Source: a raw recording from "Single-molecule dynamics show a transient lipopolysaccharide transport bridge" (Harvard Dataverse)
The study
The authors film single dye-labelled Lpt subunits (LptA, B, C, D or E), which carry LPS from the inner to the outer membrane, in bacteria inferred to be live Escherichia coli. Other recordings involve arabinose-induced LptC variants or LpxC inhibition.

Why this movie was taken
It is one of many 0.1 s per frame recordings collected for tracking individual subunits. Cells are untreated; no stimulus is recorded. Yellow to white: LptC, the inner-membrane-anchored subunit (tag and dye unknown), in TIRF, which lights only the side of each cell next to the coverslip. Blue: cell bodies from one inverted phase-contrast still taken about 35 s earlier and repeated in every frame, so it cannot show change and may be slightly offset. First 150 of 600 frames, 0 to 15.2 s; spot-rich 30.7 µm crop, 0.080 µm per pixel. Smoothed, static background subtracted, fixed contrast; no bleach or drift correction. Spots are diffraction-limited, may vanish by bleaching, blinking or leaving the lit zone, and some may be dye on the glass.

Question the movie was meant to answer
How do individual LptC molecules behave over time in untreated cells, and do they move or stay in place?

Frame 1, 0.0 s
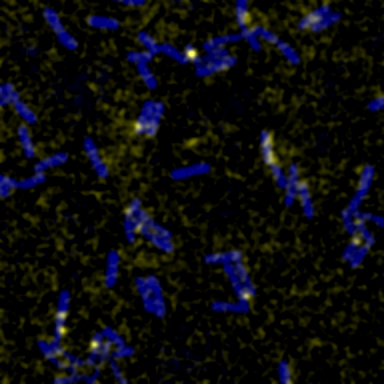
These E. coli cells build their outer membrane with the Lpt machine. From other work, LptB2FG, an ATP-driven transporter in the inner membrane, extracts LPS, and LptC receives it. LptC is held by a single transmembrane helix and carries a periplasmic β-jellyroll domain, which passes LPS to LptA and on to LptD/E at the cell surface. An LptC built into a complete bridge should be restrained by its link to the slow outer membrane, whereas LptC alone or with only its inner-membrane partners should be freer to diffuse. Mobility can therefore hint at assembly state, although slow movement alone would not prove a bridge.

At this first moment the untreated cells show sparse, uneven LptC signal. Compact spots, compatible with one or a few molecules staying nearly put during the 0.1 s exposure, lie along one rod and near the ends of others, while many cells have no distinct spot. One rod instead carries a band of signal along part of its length, perhaps several LptC molecules or mobile ones blurred during exposure. The brightest spot sits at a cell end or cell-cell junction and could be clustered LptC or dye on the glass. A single frame cannot separate mobile from confined molecules; persistence and displacement in later frames will test this.

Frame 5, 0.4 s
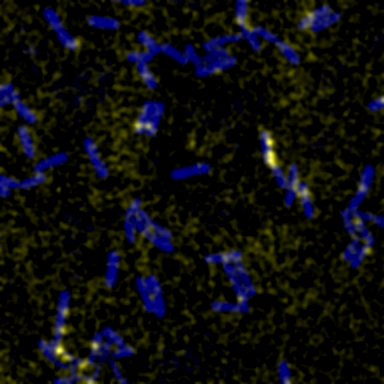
LptC shows two behaviours within 0.4 s: some signal holds its place while other signal rearranges between exposures. A spot at one edge of a tight cell group stays nearly put throughout, as expected for LptC restrained in a bridge or otherwise confined, although a similar persistent spot between cells shows that dye on the glass can look the same.

In the rod with the band, the signal strengthens and resolves into bright patches over the middle of the rod, on both sides of a constriction that probably marks a division site or the join between two cells. This favours several labelled LptC molecules there; probably some slowed, entered the lit membrane or left a dark dye state, since synthesis could not act this fast. On the long rod joined to the lower cluster, one of two spots keeps its exact place while the other wanders by a few tenths of a micrometre, so a restrained and a mobile LptC probably share one cell. Signal also brightens at the rod's base, about 1.7 µm from the still spot, probably from another molecule.

The initially brightest spot dims sharply within 0.1 s and is lost by 0.4 s without visible travel, so bleaching, blinking or departure is likelier than tracked movement.

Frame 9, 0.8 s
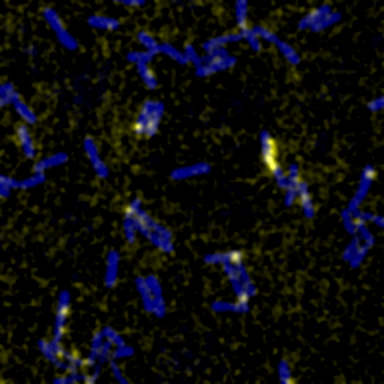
LptC continues to split into two mobility classes. At a junction between cells, LptC signal that was spread along a cell end draws into one compact spot by 0.5 s, and the spot then stays within about 0.4 µm through 0.8 s. A diffusing molecule may have been caught there, perhaps by joining a bridge, though a dye leaving its dark state or confinement at the curved pole would look similar.

On the outer rod of the right-hand chain, LptC appears at mid-cell by 0.4 s and a second spot lights at the outer pole, about 1 µm away, by 0.5 s. Both are visible together at 0.5–0.6 s before the mid-cell spot is lost, so these are probably two molecules rather than one that travelled to the pole.

In the bright rod, patches rearrange with every exposure but stay in its middle, either side of the constriction, suggesting several mobile LptC molecules that are not reaching the ends, at least on this timescale. In the last cell of the bright rod's chain, a spot settled by 0.5 s barely moves. The long-lived spot at the edge of the tight group still holds its place.

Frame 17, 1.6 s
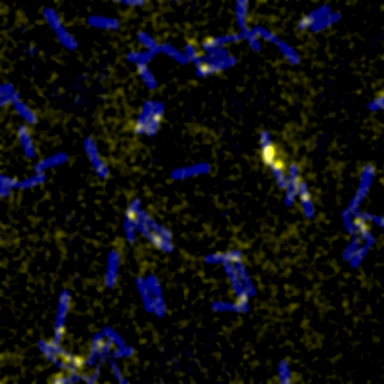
Confined and rearranging LptC coexist, and some confined states last under a second. At the lower junction of the three-cell arrangement, LptC signal stays nearly put throughout, as expected if a bridge or crowded pole restrains it, though dye on the glass remains possible. At the upper junction, the compact spot fades and spreads by 0.9 s, signal lies about 1 µm along the short rod at 1.1 s, and the junction brightens again by 1.3 s. One molecule making that round trip would be unusually fast for a membrane protein, so several molecules or blinking are likelier; this also weakens reading such shifts as single-molecule diffusion.

In the bright rod, the band resolves by 1.5–1.6 s into a compact patch and a smaller one nearer the adjoining cells, probably as several LptC molecules redistribute or slow. In the upper cell cluster, a new spot persists from 1.3 s, perhaps LptC newly confined or a dye leaving its dark state.

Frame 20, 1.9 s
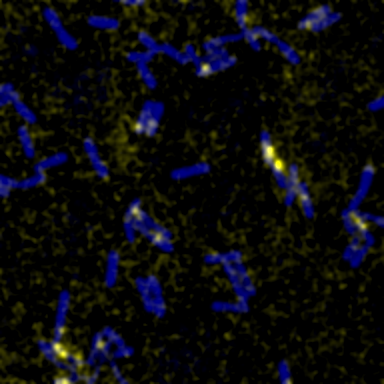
LptC confinement lasts in some places and ends in others. In the three-cell arrangement, the lower-junction signal stays put through 1.7 s, fades at 1.8 s and is lost by 1.9 s with no visible path away. The upper junction's signal briefly splits into two spots along the short rod at 1.8 s, then also fades almost to background. Single dyes bleaching or entering a dark state is the simplest explanation; release and fast diffusion, or exit from the lit membrane, cannot be excluded. These losses therefore say little about how long a bridge lasts.

In the bright rod, LptC keeps two preferred sites about 1.2–1.5 µm apart while the larger patch dims and the other recovers from a dip at 1.7 s. The sites lie on opposite sides of the constriction, so molecules could exchange between them only if the membrane is still continuous there; independent blinking fits more simply. In the wedge of touching cells below the tight group, two separate LptC spots wander only about 0.3–0.5 µm, more consistent with restrained motion than with free roaming. A spot in the upper cluster also persists.

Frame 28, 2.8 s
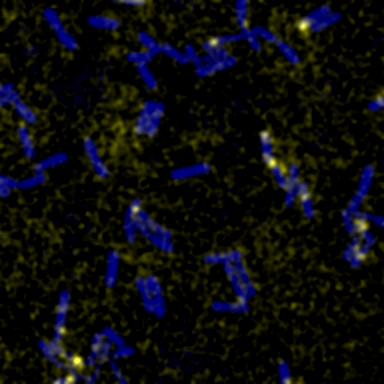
LptC retention continues at separate sites, with independent endings. In the wedge of touching cells, the spot in the paired rods fades by 2.3 s while its partner near the wedge's tip stays within a few tenths of a micrometre, as expected for LptC held in a bridge or otherwise confined. LptC is held more tightly still on the long rod joined to the lower cluster and in the last cell of the bright rod's chain, where spots stray only about 0.05 µm. The long-lived edge spot in the tight group lasts until 2.7 s, then drops out without visible travel, so bleaching or blinking is as plausible as release.

In the upper cluster, one site goes dark by 2.2 s, just as another about 2 µm away brightens and then holds to 2.8 s. The new spot is faintly present before the first is lost, so these are probably different molecules.

The bright rod loses intensity overall, and by 2.8 s its LptC also appears at the outer pole, weakening the idea of just two preferred sites. In the upper paired group, spread, shifting signal condenses at one end, perhaps as mobile LptC slows there.

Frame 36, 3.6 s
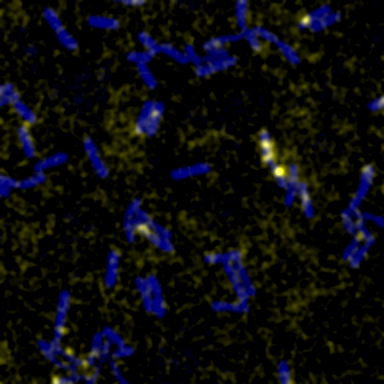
LptC keeps moving between compact and spread-out states, and the clearest case is the wedge of touching cells. LptC holds as a spot near the wedge's tip until 3.0 s, is only faint, spread signal along the cells at 3.1–3.2 s, then gathers about 1.6 µm away by 3.5 s. Release, diffusion and recapture would fit, but 1.6 µm in about half a second is very fast for a membrane-anchored protein, so a second molecule lighting up is at least as likely.

In the bright rod, LptC brightens near the adjoining cells at 3.1 s, dims, then returns by 3.5–3.6 s with strong signal toward the outer pole. This recovery shows that the earlier intensity loss was not simply permanent bleaching; blinking, mobile molecules probably contribute.

At the edge of the tight group, LptC returns by 3.1 s about 0.3 µm from the spot lost earlier, which fits a dye leaving a dark state on a retained molecule. LptC in the last cell of the bright rod's chain still holds its place. LptC at one end of the upper pair wanders by about 0.6 µm before settling from 3.2 s, looser than a fixed site. The upper-cluster spot lasts to 3.4 s without a traceable path away.

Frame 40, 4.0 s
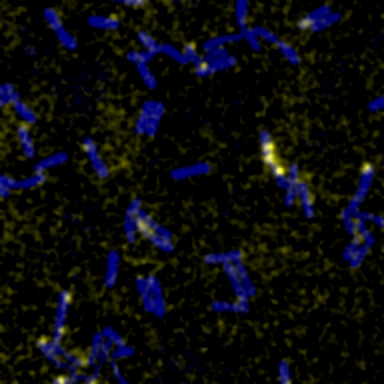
LptC in the last cell of the bright rod's chain now leaves a long-held site: after more than 3 s almost motionless, its spot shifts by 0.2–0.3 µm at 3.7–3.9 s, and by 4.0 s it is dimmer and about 0.6 µm from where it was held, while the original site has gone dark. Small successive shifts within one cell fit a restrained molecule released into slow diffusion, perhaps from its Lpt partners, although the old dye going dark as another lights nearby remains possible.

In the wedge of touching cells, LptC tightens into a compact spot at 3.7–3.8 s, dims at 3.9 s and spreads about 1 µm along a cell at 4.0 s, still overlapping the same site. Transient capture followed by release would give this sequence, but several molecules blinking could mimic it, and a pause of about 0.2 s says little about whether a bridge formed.

The bright rod shows both behaviours at once: LptC next to the adjoining cells barely moves while gradually dimming, whereas the signal toward the outer pole splits, merges and shifts with each exposure.

Elsewhere, LptC strengthens at the outer pole of the right-hand chain by 3.9 s, and a spot emerges in the upper cluster from 3.8 s; retention, or dyes leaving dark states, could explain either.

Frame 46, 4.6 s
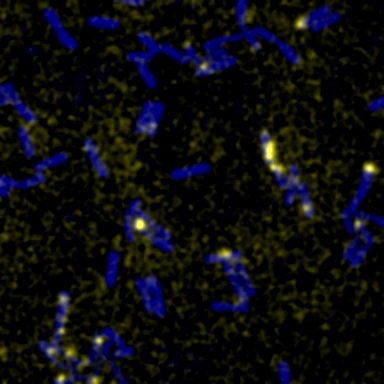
LptC in the wedge of touching cells settles again: its signal is faint and spread at 4.1–4.2 s, gathers into a spot at 4.3 s, smears slightly, then becomes bright and compact by 4.6 s, about 0.4 µm closer to the meeting point. A mobile molecule slowing there fits, perhaps on joining Lpt partners. The final brightening could also mean a second dye lighting up or LptC moving deeper into the lit zone.

In the last cell of the bright rod's chain, LptC lies near the far pole by 4.2 s, about 1.2 µm from its former fixed site, and then keeps shifting by a few tenths of a micrometre. That cell has thus gone from showing held LptC to showing mobile LptC.

On the short rod of the three-cell arrangement, LptC lies at the free end through 4.4 s, then at mid-rod from 4.5 s, still about 1 µm short of the junction. A step of about 1.3 µm in 0.1 s is too fast for ordinary diffusion of one membrane protein, so switching between molecules is likely.

In the bright rod, LptC beside the adjoining cells shifts about 0.5 µm toward the constriction by 4.2 s and then dims, while the outer patch holds until 4.5 s, so the earlier fixed-versus-mobile division was not lasting. LptC at the right-hand chain's outer pole and in the upper cluster stays put, consistent with retention.

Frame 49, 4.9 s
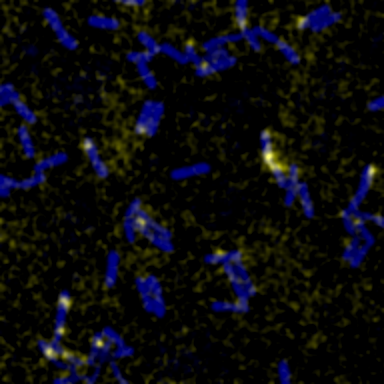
LptC in the wedge is retained only briefly: the compact spot stays bright and in place through 4.7 s, broadens and dims at 4.8 s, and leaves a weak remnant about 0.3 µm away by 4.9 s. Release into faster diffusion would blur the signal this way, but no path leads away. One of two dyes going dark, or LptC moving out of the lit zone, would also leave a remnant, so this does not show a bridge coming apart.

In the bright rod, the elongated LptC patch on the outer side of the constriction shortens from its outer end, while the site across the constriction dims at 4.7 s and brightens again. Several mobile or blinking molecules redistributing would do this; the patch's centre itself moves by no more than a few tenths of a micrometre, and its brightest part saturates, so no single molecule can be followed.

LptC near the middle of the short rod and at the right-hand chain's outer pole dims almost in place, consistent with retained molecules whose dyes bleach or blink. A new signal at the pole of the isolated rod beside the tight group appears at 4.8 s and persists.

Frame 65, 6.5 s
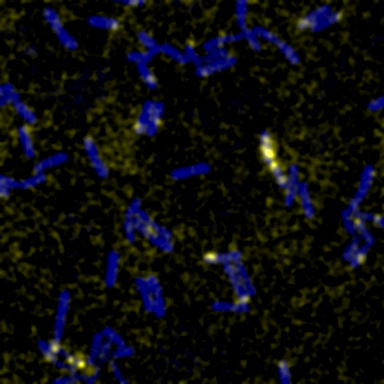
LptC shows both behaviours side by side in the long rod joined to the lower cluster: one spot has kept its place to within about 0.05 µm since the first frame, while another in the same rod roams over about 1.5 µm. The still spot keeps steady brightness and is lost in a single exposure at 5.8 s, as expected when one dye bleaches, so its hold of at least 5.7 s is probably cut short by the dye. LptC tied into a bridge would be this still, although dye on the glass beneath the cell would be too.

In the wedge, LptC lies about 1.6 µm along the paired rods at 5.7 s; at 5.8 s two spots coexist, so the next position is probably a second molecule. That one stays within about 0.3 µm to 6.1 s, then steps about 0.6 µm toward the meeting point by 6.3 s, plausible for diffusion in the inner membrane.

LptC at the isolated rod's pole stays put through 6.2 s before dimming. In the lower cluster, two LptC sites about 1.3 µm apart turn very bright by 6.0 s, then weaken; several dyes lighting up together is likelier than one molecule. The bright rod has lost little LptC signal overall, so bleaching is not dominant there. The short rod's free end lights abruptly by 6.5 s after about two seconds dark, fitting dye recovery or fresh arrival.

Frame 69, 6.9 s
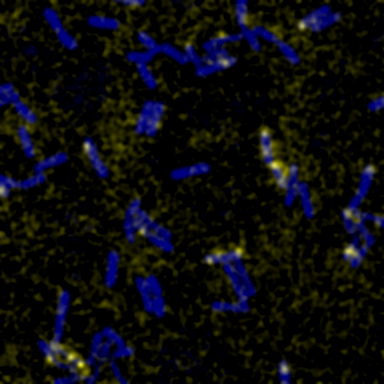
LptC in the outer part of the bright rod redistributes: the concentrated patch beside the constriction fades by 6.7 s, while a separate spot steps about 0.6 µm out to the outer pole between 6.5 and 6.8 s. Steps of about 0.2 µm per exposure fit one molecule diffusing in the inner membrane, with dark states or bleaching explaining the patch's loss. Two sites on the other side of the constriction were already lit before the patch broke up and remain so; the resulting four spots along the rod therefore need not have spread from one place, and no signal can be followed across the constriction.

On the short rod, LptC stays at the free end while a second spot emerges at the junction by 6.8 s. Both coexist to 6.9 s, so at least two molecules are probably present, supporting the reading that earlier end-to-end "jumps" were switches between molecules.

In the lower cluster, one bright LptC site holds nearly still through 6.8 s, then weakens into a string of spots, either through release or because other molecules become visible. LptC near the pole of the isolated rod beside the tight group drifts by about 0.6 µm, so it is no longer strictly held.

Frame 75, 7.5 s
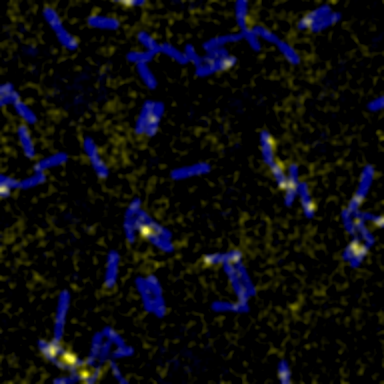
LptC in the wedge of touching cells is held again, now in the paired rods about 1.2 µm from the meeting point: a compact spot stays within about 0.3 µm for the whole 0.6 s, dips at 7.4 s and is brightest at 7.5 s. Capture in a bridge would fit, as would confinement between the two rods; the recovery in place favours blinking or a second dye over release and return.

In the lower cluster, the string of LptC signal gathers into one bright spot by 7.1–7.2 s, which stays nearly put while two neighbours 1.5–2 µm away become distinct. Several molecules are probably slowing or lighting up at separate sites.

The bright rod loses most LptC signal along its outer part between 7.1 and 7.3 s, leaving it mainly on the side of the constriction nearer the adjoining cells. A spot at the last chain cell's far pole, clear by 7.5 s, is unlikely to be the same LptC, because membrane proteins do not cross between separate cells.

LptC at both ends of the short rod remains visible together in most exposures, strengthening the two-molecule reading.

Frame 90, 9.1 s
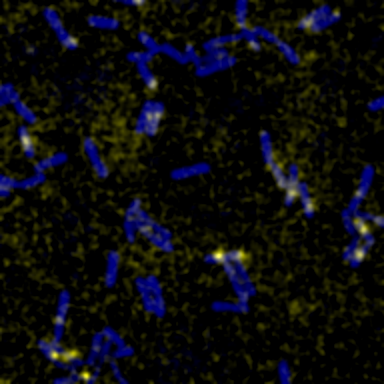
LptC in the wedge's paired rods keeps its long hold: the compact spot barely moves through 8.6 s, making about 1.7 s in all, then fades in place and is almost lost by 9.1 s. Retention for well over a second fits LptC tied into a bridge or confined between cells. No outward path appears, so bleaching, blinking or exit from the lit zone could have ended the signal, and the true hold may be longer.

On the short rod, LptC stays near the free end to 8.8 s, drops out at 8.9 s, and signal reappears about 0.6 µm farther in, brighter, at 9.0–9.1 s, while a junction signal fades and returns. One slowly moving molecule could do this, but the gap and the brightening favour a second dye lighting nearby.

The bright rod regains a spot about 0.8 µm from its outer pole, which holds its place from 7.6 to 8.8 s and peaks at 8.4 s, alongside a weaker site across the constriction; both then blur and dim. The earlier loss was therefore reversible, fitting retained molecules that blink. In the lower cluster, the main spot repeatedly splits and merges while one neighbour keeps its place.

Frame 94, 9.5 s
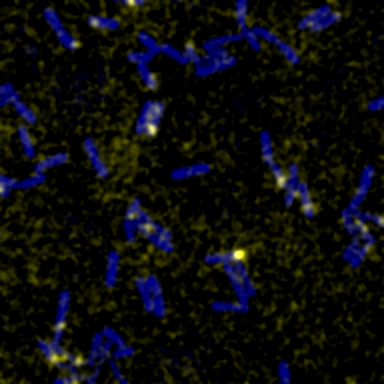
LptC at the short rod's junction appears to change from mobile to restrained: its broad signal at 9.1–9.2 s becomes a very bright, compact spot by 9.3 s and then barely moves. A molecule that slows concentrates its light, so capture, perhaps by Lpt partners, could sharpen the spot, while a second active dye may add brightness. The separate LptC signal about 1.6–1.8 µm along the rod weakens at 9.2 s and vanishes as the junction brightens. Travel that far between exposures would be extraordinarily fast for a membrane protein, so that dye more likely went dark.

In the wedge, LptC lights up near the meeting point from 9.2 s, while the spot in the paired rods, nearly lost at 9.1 s, sharpens again within 0.4 µm of its old place by 9.4 s. The two lie about 1.5–1.8 µm apart and coexist to 9.5 s, so at least two molecules are probably present, and the recovery in place makes the earlier fading look like blinking rather than release.

LptC in the bright rod settles beside the adjoining cells, while the last chain cell's far-pole spot holds its place, consistent with retention. One lower-cluster site fades in place by 9.4 s, without showing whether LptC left or bleached.

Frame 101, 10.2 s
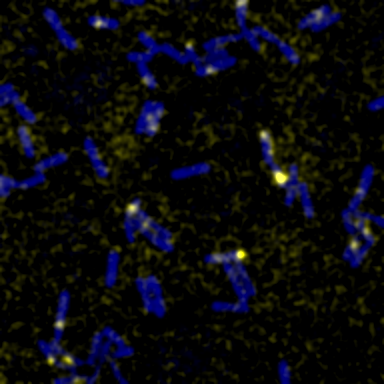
LptC settles into a strong, confined pool in the bright rod. Broad, shifting signal beside the adjoining cells through 9.8 s becomes a compact, very bright patch by 10.0 s and holds there to 10.2 s. Several molecules slowing or becoming visible together fits better than one being captured. A second signal appears at mid-cell at 9.6 s and then at the outer pole from 9.8 s, showing that not all LptC is held in that patch.

At the short rod's junction, LptC dims by 9.8 s and recovers at nearly the same site by 10.0 s. Retention with blinking or changing depth is the simplest reading, so the earlier sharp brightening need not have marked capture.

In the wedge, LptC moves about 0.5 µm along the cells between 9.8 and 10.0 s, then stays put, plausible for one molecule diffusing and pausing. In the upper pair, a compact spot that had lasted about 3 s near one end is gone by 10.1–10.2 s, while a separate LptC signal about 0.9 µm away remains. The two coexist from 9.6 to 10.0 s, so the loss is better explained by one dye going dark than by a molecule spreading out.

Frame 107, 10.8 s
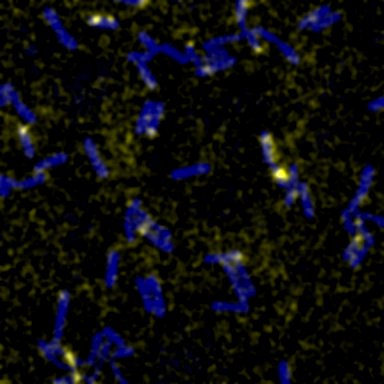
LptC keeps its densest pool in place in the bright rod while other LptC there stays changeable. The strong patch beside the adjoining cells holds for the whole 0.6 s, but the outer-pole signal spreads inward at 10.5 s, fades by 10.7 s, then returns as a band by 10.8 s. A retained population alongside diffusing or blinking molecules fits this well, though holding still does not show that bridges formed.

In the wedge, LptC at the upper tip fades in place and is nearly lost by 10.6 s, while a faint signal about 2 µm away sharpens by 10.5 s. Both are visible together, so this is probably two molecules. The second then drifts about 0.4 µm and blurs, as LptC diffusing in the inner membrane would.

At the short rod's junction, LptC dims sharply by 10.4 s without a traceable path, then resolves into two spots about 1 µm apart at 10.7 s and merges into a band. Several molecules are likely, so the dimming is more simply one dye going dark than release.

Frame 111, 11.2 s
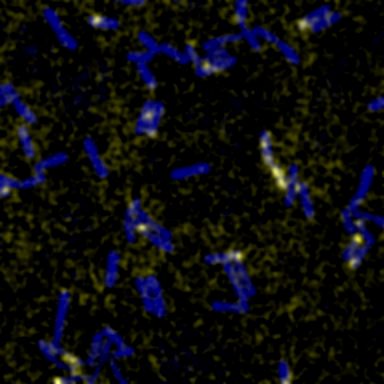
LptC in the bright rod's pool loosens after holding its place for about a second: the patch beside the adjoining cells stays compact through 10.9 s, lengthens from 11.0 s, and by 11.2 s is a dimmer band more than 1 µm long. Several molecules regaining mobility would spread this way, though unequal blinking within the pool could contribute. The pool therefore looks more like temporary crowding or confinement than a group of stably bridged molecules.

At the short rod's junction, LptC brightens abruptly into a compact spot at 10.9 s, extends inward at 11.0 s, then dims almost in place. This recovery supports reading the previous dimming as a dye going dark.

LptC in the wedge alternates between compact and blurred but stays within roughly 0.4 µm, as expected for slow or restrained motion. At the isolated rod near the upper cluster, one of two LptC spots is lost by 11.0 s while its partner barely moves, so the two molecules behave independently.

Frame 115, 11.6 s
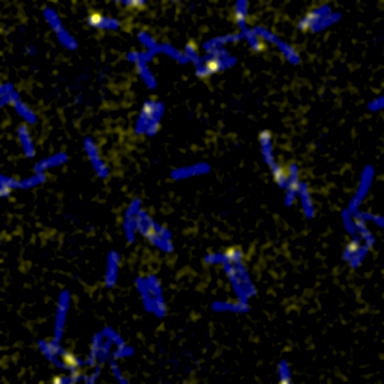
LptC disperses in some cells while becoming more compact in others, so there is no shared shift in mobility across the untreated population. In the bright rod, the band beside the adjoining cells shrinks to a weaker patch as several sites along the rod appear and dim, leaving a separate outer-pole spot by 11.6 s. Mobile LptC spreading out of the pool would contribute, but the overall loss of signal also requires dyes going dark, bleaching or leaving the lit membrane.

On the short rod, LptC leaves the junction in steps of about 0.2–0.3 µm, lying some 0.7 µm inward by 11.6 s. This unbroken path suits a single molecule diffusing in the inner membrane, so LptC seen at the junction is not permanently held there.

In the wedge, the compact LptC spot broadens at 11.3 s, is lost by 11.4 s, and a faint spot emerges about 0.8 µm along a cell at 11.6 s. Release, diffusion and renewed slowing would fit, though the gap prevents linking them.

By contrast, LptC in the lower cluster condenses by 11.4 s at one site that drifts slowly and another that barely moves, consistent with slowing or capture. The surviving LptC spot at the isolated rod near the upper cluster brightens strongly in place, more like a second dye lighting up or a change in depth.

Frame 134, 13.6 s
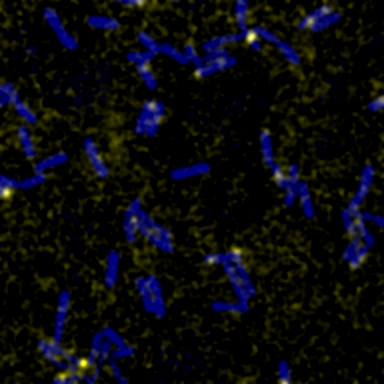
LptC shows clearer differences between slow-moving and retained molecules. On the isolated rod beside the tight group, a spot appears at one pole by 12.1 s, lies about 0.4 µm farther in by 12.6 s and is near mid-cell by 13.3 s as it fades. These successive steps suit a single molecule diffusing slowly in the inner membrane better than a bridged one. In the wedge, two LptC spots over 1.5 µm apart coexist from 12.2 to 13.0 s; the one in the paired rods wanders and fades while the one at the meeting point barely moves through 13.6 s, consistent with retention.

On the short rod, LptC becomes bright and spread out from 12.0 s, with three spots visible together at 12.5 s, then dims by 13.2 s. At least three molecules are probably active there, so motion cannot be assigned to one of them.

In the bright rod, the pool beside the adjoining cells brightens again from 11.9 s at nearly the same place, then weakens into small spots by 13.3 s. It never went fully dark, so one site probably held LptC throughout while dyes blinked or molecules exchanged.

LptC on the rod near the upper cluster dims and returns twice at one pole before disappearing, fitting blinking of a retained molecule. The upper-cluster spot, steady until 12.2 s, is lost by 12.6 s without a visible path.

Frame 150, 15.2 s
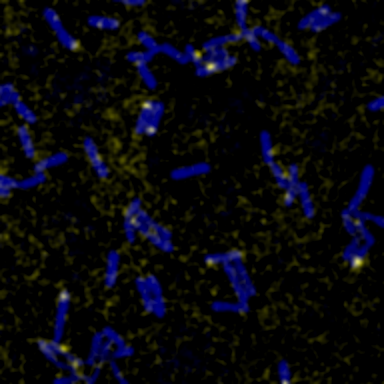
LptC ends this 15 s record still mixed between lasting retention and movement. At the wedge's meeting point, its spot flickers but keeps its place to within about 0.1 µm to 15.2 s, about 3 s in all and the longest hold in the wedge. This fits LptC tied into a bridge better than the earlier brief pauses did, although confinement between cells, dye on the glass or successive dyes at one site remain possible.

In the bright rod, LptC beside the adjoining cells is lost by 13.7 s. At 14.2 s an outer-pole spot and a second one about 1.1 µm farther in are visible together; the pole spot is then lost while the inner one barely moves to 14.8 s and dims. Two molecules are likelier than one that moved inward and slowed.

On the isolated rod beside the tight group, mid-cell LptC reappears at 13.9 and 14.9 s. The earlier fading was thus probably blinking, and the drifting molecule may have slowed there. From 14.9 s, spots coexist at opposite ends of the tight group, so at least two molecules are probably present. LptC at the inner end of the right-hand chain, away from the outer pole seen earlier, settles from 14.3 s and then stays within about 0.3 µm.

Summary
From other work, LptB2FG extracts LPS from the inner membrane and passes it through LptC to LptA and LptD/E (PMC6744409). Outer-membrane proteins and LPS are essentially immobile (PMC11912417), so LptC in a complete bridge should be nearly still; LptC outside one should diffuse more freely.

In these untreated cells, LptC showed both restrained and mobile behaviour from 0 to 15.2 s, with no shared shift across the cells. On the long rod joined to the lower cluster, one spot stayed within about 0.05 µm for 5.7 s and vanished in one step, while another roamed the same rod. In the last cell of the bright rod's chain, LptC held from 0.5 to 3.6 s, then moved about 1.2 µm by 4.2 s. The wedge of touching cells showed holds at different places: near its tip (1.8–2.9 s), in its paired rods (6.9–8.6 s) and at its meeting point (12.1–15.2 s). On the isolated rod beside the tight group, LptC drifted from pole toward mid-cell between 12.1 and 13.3 s. The bright rod, probably a dividing cell or two joined cells, held a strong patch beside its neighbours from about 9.6 to 13.1 s. Most endings left no path, so bleaching or blinking probably ended many of them.

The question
The movie answers this partly: LptC does both. Some spots keep their place for two to six seconds (long rod, 0–5.7 s; edge of the tight group, 0–2.7 s; last chain cell, 0.5–3.6 s; wedge meeting point, 12.1–15.2 s), whereas others shift in small steps (short rod, 11.3–11.6 s; isolated rod, 12.1–13.3 s). In two recordings of the outer-membrane subunit LptE from the same dataset, tracked spots typically strayed only 0.05–0.06 µm over 0.8 s; LptC here typically strayed about 0.19 µm, and only about one in eight tracks stayed within 0.1 µm. Most trackable LptC was thus looser than LptE, with a minority as still. A held-to-mobile change is suggested at 3.6–4.2 s, but not proven. Larger apparent jumps are probably different molecules, as coexisting spots on the short rod at 6.8–6.9 s support. Overlap, blinking and dye on the glass prevent reliable diffusion rates, fractions or bridge lifetimes, and staying put does not itself show that LptC is in a bridge.

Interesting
First, the bright rod gathers LptC at its end beside the adjoining cells twice (3.1–4.0 s and about 9.6–13.1 s). This could be a membrane site that holds several molecules temporarily; confidence is low to moderate, because one rod and blinking dominate the evidence. Sparser labelling, colocalisation with LptB or LptD, and a membrane-protein control would test it.

Second, LptC signal is very uneven between cells: the bright rod is rich while the central isolated rod has no distinct spot in any frame. The difference is clear, but its cause is not; expression, dye entry, labelling, earlier bleaching or contact with the lit zone could differ. Whole-cell imaging beside total-protein staining would separate these.

Third, a still and a roaming LptC share the long rod at the same time, and the still one is as tight as LptE. They might be bridged and unbridged LptC, but confidence is low to moderate because dye stuck to the glass under the cell would look as still. Two-colour tracking with LptD, and LptC unable to bind LptA, would help; repeating at several laser powers would show how far dye loss truncates the holds.

